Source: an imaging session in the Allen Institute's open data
# A sustained, picture-dependent level of inhibitory activity in mouse visual cortex

A picture flashed for a quarter of a second might be expected to produce a brief pulse of inhibition in visual cortex. In this mouse's calcium signals such pulses were only ripples. Beneath them, inhibitory neurons held a level of activity that depended on which picture was being repeated and lasted through the grey gaps between flashes. One of eight pictures, whose flashes evoked little, lifted nearly half of the cells to about twice their usual signal. When the pictures ended after an hour, the same cells rose higher still.

The mouse added some experiments of her own. She quit the task, resumed and quit again, running most of the time. She almost never reported one particular picture, although her inhibitory neurons signalled its arrival clearly. And whenever she stopped to drink, nearly the whole inhibitory population dipped.

## The circuit and the experiment

Other work has divided cortical inhibitory neurons into a few families. Parvalbumin (PV) cells inhibit the cell bodies of excitatory neurons, and somatostatin (SST) cells inhibit their dendrites. VIP cells mainly inhibit SST cells, and so can release excitatory neurons from inhibition. Lamp5 cells, common near the surface, supply slow and diffuse inhibition. Here all families were labelled together with the calcium indicator jGCaMP8s. Any assignment of a result to a family is therefore a guess, and more inhibitory activity need not mean more inhibition of excitatory cells.

The animal was a four-month-old female in the Allen Institute's change-detection training, at a stage that uses natural photographs. One picture was flashed every 0.75 s, typically 13 times, and then replaced by another. Licking just after the replacement earned water. The hour held 4,802 flashes, with none omitted. I call the pictures A to H. The two that matter most, B and G, are numbers 62 and 77 in the Institute's set. The pictures themselves were not available to me.

Eight planes of primary visual cortex, 400 µm wide and 38 to 314 µm deep, were each imaged 9.5 times a second. They span roughly layer 1 to the bottom of layer 2/3. The results concern 313 cell bodies with clear signals, away from the edges of the field. Activity is given as ΔF/F, the percentage by which fluorescence exceeds a cell's baseline. The mouse ran for 79% of the time and averaged 36 cm/s, so this is mostly the cortex of a running animal.

## One picture holds nearly half the cells high

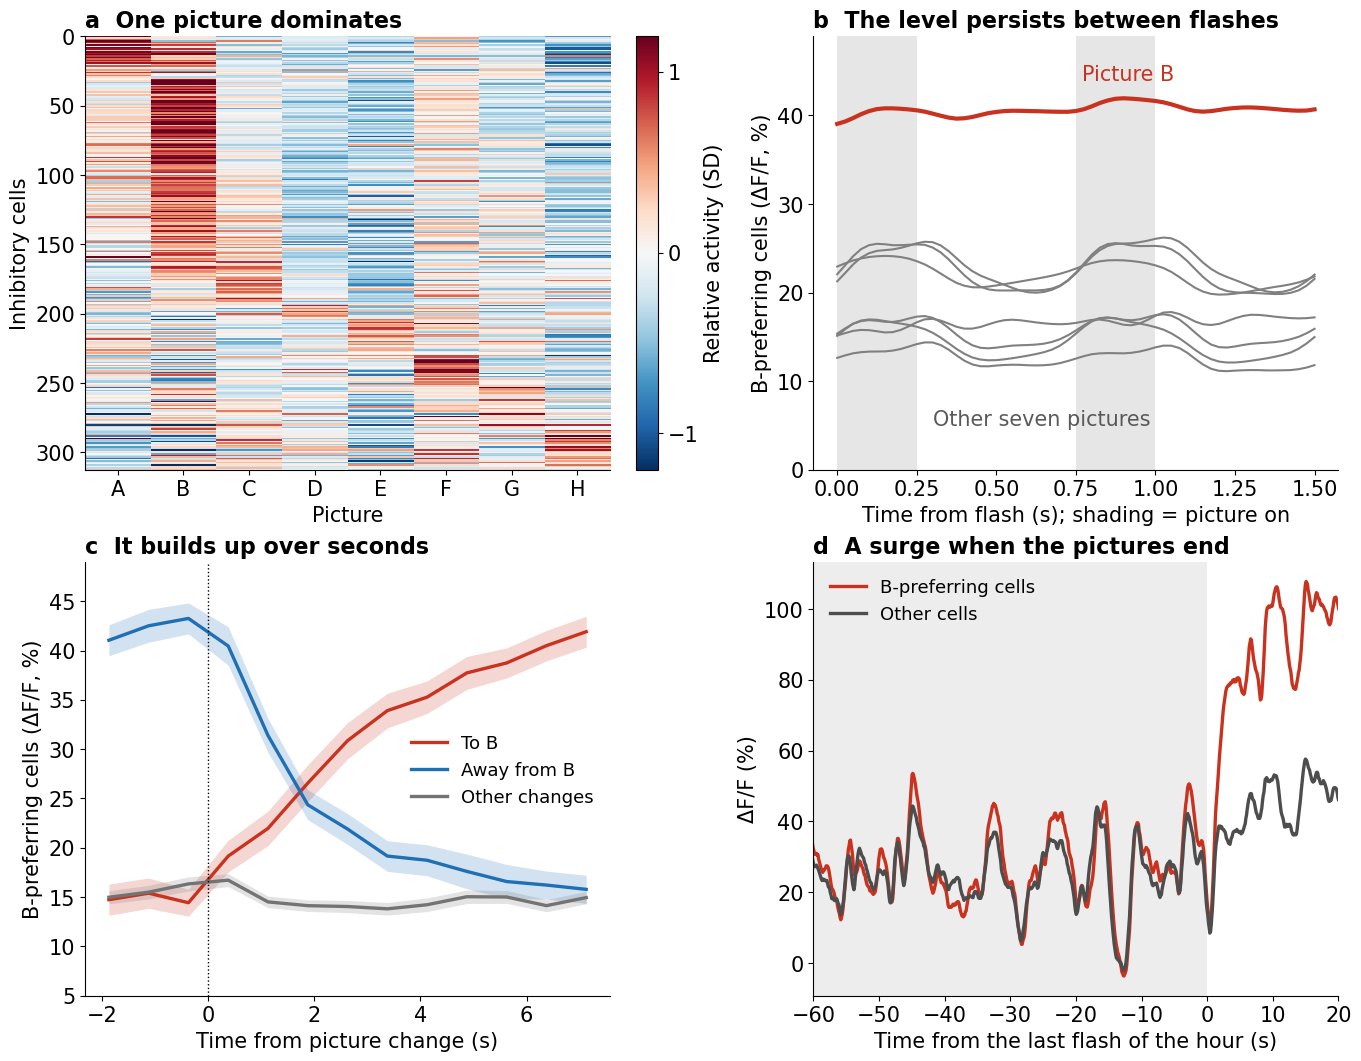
Almost every cell, 310 of 313, distinguished among the pictures. Their preferences were lopsided. Picture B was the favourite of 141 cells (45%), and no other picture claimed more than 34. Panel a orders the cells by their preference while the mouse worked and shows their activity while she did not. The bias is the same in both states, so it does not depend on licking or reward.

On trials not used to select them, B-preferring cells averaged 41% ΔF/F during B and 18% during the other pictures. All 35 sequences of B lifted them above the median for the other pictures. Yet as a group they hardly followed B's individual flashes. They stood at 42% while it was on the screen and 41% at the end of the grey gap (panel b). Single cells rippled by about 5 percentage points, but peaked at different moments and partly cancelled. Judged by the rise that each flash evoked, fewer than a tenth of the 313 cells preferred B, whereas about 60% preferred C or G. The flash response thus misses the population's favourite, although for the other seven pictures it agreed moderately with the level.

Running does not explain the effect. The mouse ran at 48 cm/s during B and 43–49 cm/s during the others. On the few occasions when she stood still, B still raised these cells, to 25% against 4%. Nor is it glow from the surrounding mesh of axons and dendrites, the neuropil: 135 cells preferred B even with that signal wholly subtracted. The effect was not universal, since 23 cells were least active during B.

My guess is that B is a weak stimulus for this patch of cortex, and that the cells rise because a brake is lifted. VIP and SST cells inhibit each other. VIP cells favour low contrast and are often suppressed by high contrast, whereas SST cells favour high contrast (Millman et al., 2020, eLife). A picture with little local contrast could tip that balance. The account is incomplete, however. Picture F evoked similarly small flash responses without a comparable lift, and 45% of inhibitory cells is more than the VIP family alone is likely to supply.

## Calcium takes seconds to follow a change of picture

After a change to B, the B-preferring cells climbed for about ten flashes (panel c, with the effects of running and reward removed). The time constant was 4.0 s, with a 95% interval of 2.7–6.6 s. After a change away from B they fell with a time constant of 2.0 s (1.5–2.6 s). When the mouse was not working, both values were about 2–3 s, so the rise may be no slower than the fall.

Much of this slowness may belong to calcium rather than to firing. These cells' fluorescence typically decayed over about 2 s. Firing, as inferred by removing that decay, made more than half its rise on the first flash of B and was back to normal by the second flash of the next picture. It stayed about twice as high as usual through B's grey gaps, so the sustained level is probably more than a calcium tail.

Such inference can also erase truly slow firing, and a smaller climb remained even so. Gradual strengthening during a sustained stimulus has been described in VIP and PV cells, alongside weakening in most SST cells (Heintz et al., 2022, Nature Communications). A slow shift in that balance could contribute. So could a gradual change in pupil size, which I could not measure.

During repeats, the pattern of calcium levels identified the picture on more than 99% of held-out flashes, even late in the grey gap. On the first flash of a new picture, that pattern still indicated the old one 95% of the time, while the pattern of rises indicated the new one 85% of the time. This need not be a memory. Inferred firing indicated the new picture on over 90% of first flashes, and the old one on only 1%.

## The largest activation came when the pictures stopped

The recording continued for 20 s after the last flash, presumably with a blank screen. Within about three seconds the population surged, and it stayed high to the end (panel d). Over the last 17 s it averaged 67% ΔF/F. The task average was 17%, and the highest equally long stretch of the task reached 37%. For 162 cells, this was the most active such stretch of the session. The mouse did not lick, and she ran more slowly than usual.

B-preferring cells reached 92%, and the others 46%. Across cells, preference for B predicted the size of the surge with a rank correlation of 0.58; no other picture exceeded 0.15. This fits the idea that B acts somewhat like an absent picture. VIP cells are known to ramp up when an expected flash of a familiar picture is omitted (Garrett et al., 2020, eLife).

The 20 s before the first flash of the hour leaned the same way. Against a baseline held fixed for the session, B-preferring cells then stood at 26%, above their task average of 18%, while the others stood at 5%, well below their 17%. An absence of pictures thus seems to favour these cells, but is not sufficient for a surge. That may be a rebound from an hour of stimulation, or a startled animal's response to the ending.

The cells that surged were also those that fluctuated together most strongly during other pictures. Allowing for this reduced the correlation with B preference to 0.27, so B and the ending may partly be two ways of exciting one easily recruited network. The surge happened only once.

## Deep cells follow flashes and running more closely

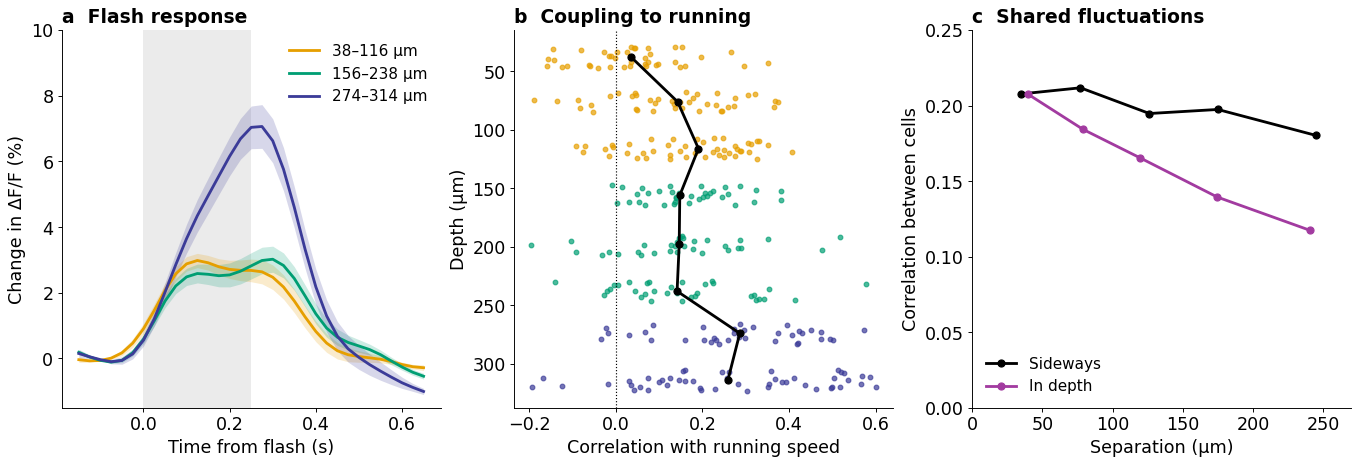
By the end of a flash, activity had risen in 223 cells and fallen in 53. Suppressed cells made up 22% of those in the top three planes (38–116 µm) and nearly as many in the middle three, but only 7% in the bottom two (274–314 µm). Superficial cells on average levelled off about 0.1 s into the flash, whereas deep cells kept climbing until it ended (panel a). The median rise was 1.9% ΔF/F near the surface and 6.9% at depth. Preference for B ran the other way, from 54% of superficial cells to 33% of deep ones.

Running was positively related to activity in 224 cells and negatively in 21. The median correlation with speed was 0.04 in the topmost plane and 0.28 in the bottom two (panel b). Picture identity predicted about 17% of a typical cell's variance at every depth, while running predicted 4% near the surface and 13% at depth. What mattered most was whether the mouse moved at all. Superficial cells went from 12% ΔF/F at rest to 21% at 10–25 cm/s, and were no higher above 55 cm/s. Deep cells went from 4% to 16% and then to 20%. Their fluctuations also faded sooner, in about 2.4 s against 6.1 s near the surface, which could reflect either firing or calcium clearance.

The differences in flash response and running shrank but survived when the neuropil signal was wholly subtracted. They probably reflect a changing mixture of cells, with Lamp5 and VIP cells above and more PV and SST cells near the input from layer 4. Running is known to raise activity in VIP, SST and PV cells during visual stimulation (Pakan et al., 2016, eLife). PV cells also become more positively coupled to running below about 300 µm (Dipoppa et al., 2018, Neuron).

## Activity is dense and widely shared

These neurons, chosen for their clear signals, were rarely quiet. The median cell was measurably above its own floor 73% of the time. Its lifetime sparseness was about 0.1 measured from that floor and 0.25 from its baseline, on a scale where 0 means equal activity for all pictures and 1 means activity for only one. Its large excursions, those of at least 30% ΔF/F, came about four times a minute and lasted about 2 s. These are probably swells in ongoing firing, not single spikes.

With the effects of pictures, running and reward removed, 86% of cell pairs still fluctuated together. The mean correlation was 0.16, or 0.11 with the neuropil wholly subtracted. Pairs of B-preferring cells averaged 0.28, and pairs of other cells 0.10. Sideways distance mattered little. Within a plane, correlation fell from 0.21 for neighbours to 0.18 at 200–300 µm. A similar separation in depth brought it down to 0.12 (panel c). Part of that fall came from the deepest plane, whose cells were weakly correlated even with each other.

Neighbours were no more alike in picture preference than distant cells at similar depth, with correlations of 0.22 and 0.20. At this scale the inhibitory network is nearly uniform sideways and changes gradually with depth. Inputs that spread widely within a layer, or the changing mixture of families, could each produce that arrangement.

## The cells signal changes that the mouse ignores

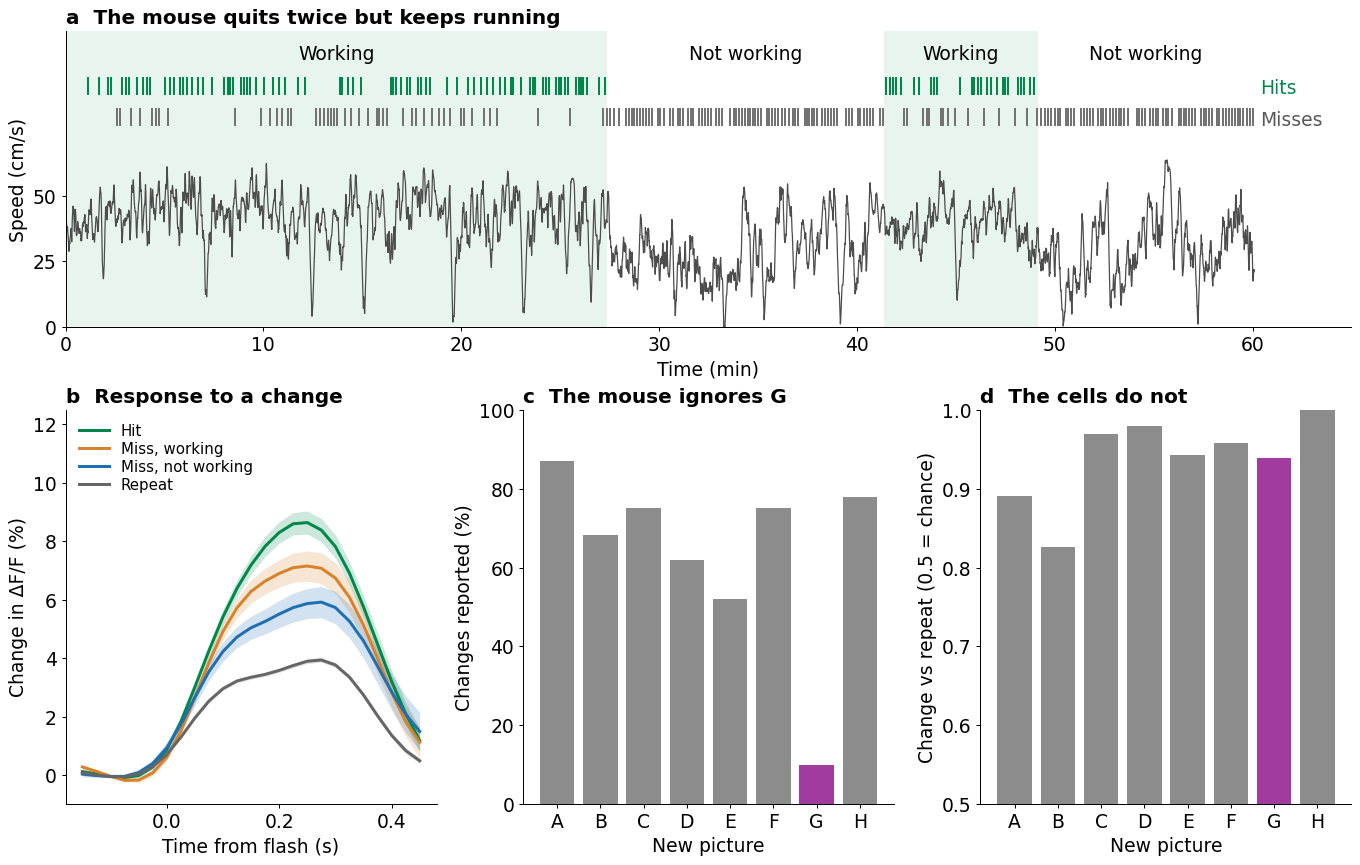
The mouse worked for 27 minutes, quit for 14, worked for 8 more and then quit for good (panel a). While working she reported 107 of 169 changes (63%), with a median delay of 0.56 s, and licked to only 3% of comparable repeats. In the other two periods she reported none of 143.

A new picture evoked nearly twice the rise of a repeated one, 6.4% against 3.4% ΔF/F. The rise was larger in 174 cells and smaller in 12. The probable cause is that inputs carrying the repeated picture have adapted, while those carrying the new one are fresh. Models built on such adaptation partly reproduce neural responses and errors in this task (Hu et al., 2021, PLoS Computational Biology).

Reported changes evoked somewhat more than missed ones (panel b). For the same picture, the difference was 1.5–2 percentage points. It preceded the lick, but the mouse was already braking, so it need not be a cause of her decision. Preparing to lick was not sufficient, however: repeats that drew a mistaken lick showed no enhancement.

Picture G separates the signal from the decision. While working, the mouse reported only 2 of 20 changes to G, against 105 of 149 changes to other pictures (panel c). She barely slowed down for it, yet she reported 15 of 21 changes away from it. Her inhibitory neurons had no such blind spot. Missed changes to G evoked about 3 points more than its repeats, against an excess of 4.3 on reported changes. The population separated G's first flash from its repeats with a score of 0.94, where 0.5 is chance and 1 is perfect (panel d). The score for all pictures together was 0.93.

The evidence was therefore present in primary visual cortex, and the failure probably lay in how it was used. Mice commonly find some picture transitions harder than others (Hu et al., 2021). This one may have learned a rule that favours features G lacks, although nothing here tests that.

Quitting weakened the response to a change by about 30%, from 7.5% to 5.2% ΔF/F. The response recovered when she resumed and fell again when she quit, and running explained little of this. The change score fell to 0.86, but repeated pictures remained identifiable on more than 99% of flashes. During steady running, mean activity was 19% when she worked and 18% when she did not. A subtle pattern of levels across cells did mark the two states, but her gait changed too, from 6 halts a minute to 13. Once recent running was allowed for, that pattern was no stronger than chance.

## Stopping to drink doubles the dip

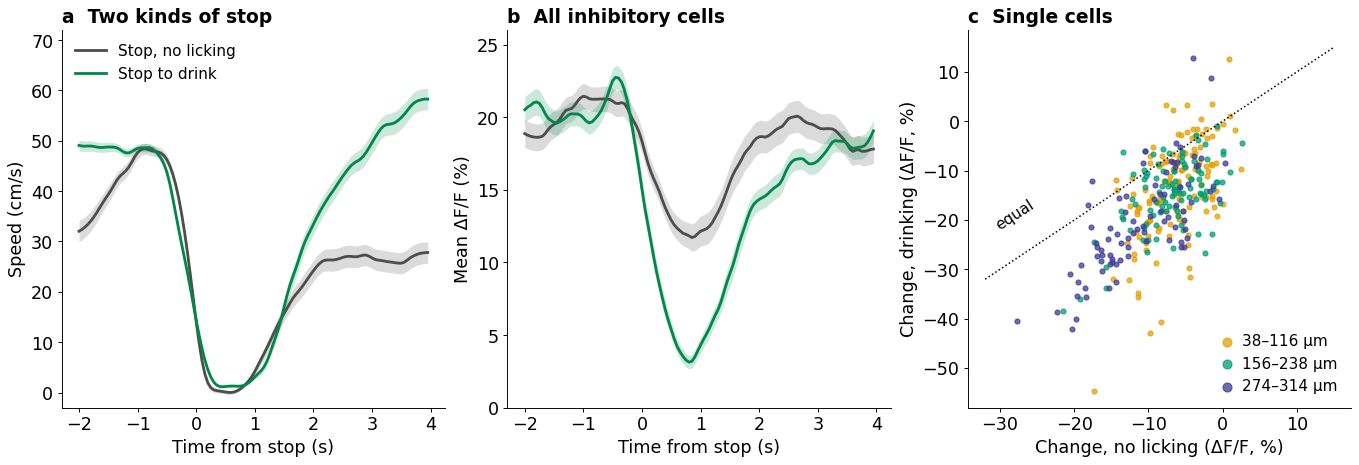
The mouse made 117 abrupt stops without any licking, nearly all while she was not working, and 104 to collect water. The wheel slowed almost identically in both cases (panel a), and the population started from the same level of 20% ΔF/F.

An ordinary stop lowered activity by 7.8 percentage points, with 258 cells falling reliably and one rising. A stop to drink lowered it by 15.9 points, with 295 cells falling and four rising (panel b). That brought the population, within a second, to about its level during sustained rest. Cells that dipped most in one case tended to dip most in the other (correlation 0.65, panel c), and the deepest cells dipped furthest. Longer ordinary stops gave deeper dips, but the extra fall remained after allowing for duration, speed and starting level. Twelve stops with unrewarded licks gave a fall of only about 4 points. Ten lick-free stops during work gave a similarly small, though uncertain, fall.

The brain did move during drinking, which produced false signals in the excluded cells at the edge of the field. But cells slipping out of focus would not explain why the neuropil dimmed as well. And 94% of cell bodies still dipped with the neuropil signal wholly subtracted.

Few cells were excited promptly, although reward activated 83% of the VIP cells analysed across the cortex of mice learning an auditory task (Szadai et al., 2022, eLife). In that study, however, VIP cells in visual cortex tended to respond slowly. Here 37 cells did rise 1.5–3 s after the water and could be their counterparts, but by then the mouse was accelerating again. My guess for the dip is that drinking withdraws the arousal-related drive of running more completely than a brief pause does.

## What this session adds

In this one mouse, the inhibitory population did not simply echo each flash. Its level reflected which picture was being repeated and whether the animal was moving, while engagement in the task showed mainly in its response to a change. Measuring each flash against the preceding grey screen would have ranked B among the weakest pictures, when it produced the most inhibitory activity of all. Whether that sustained activity restrains excitatory neurons or releases them depends on which families carry it, and this recording cannot tell them apart.

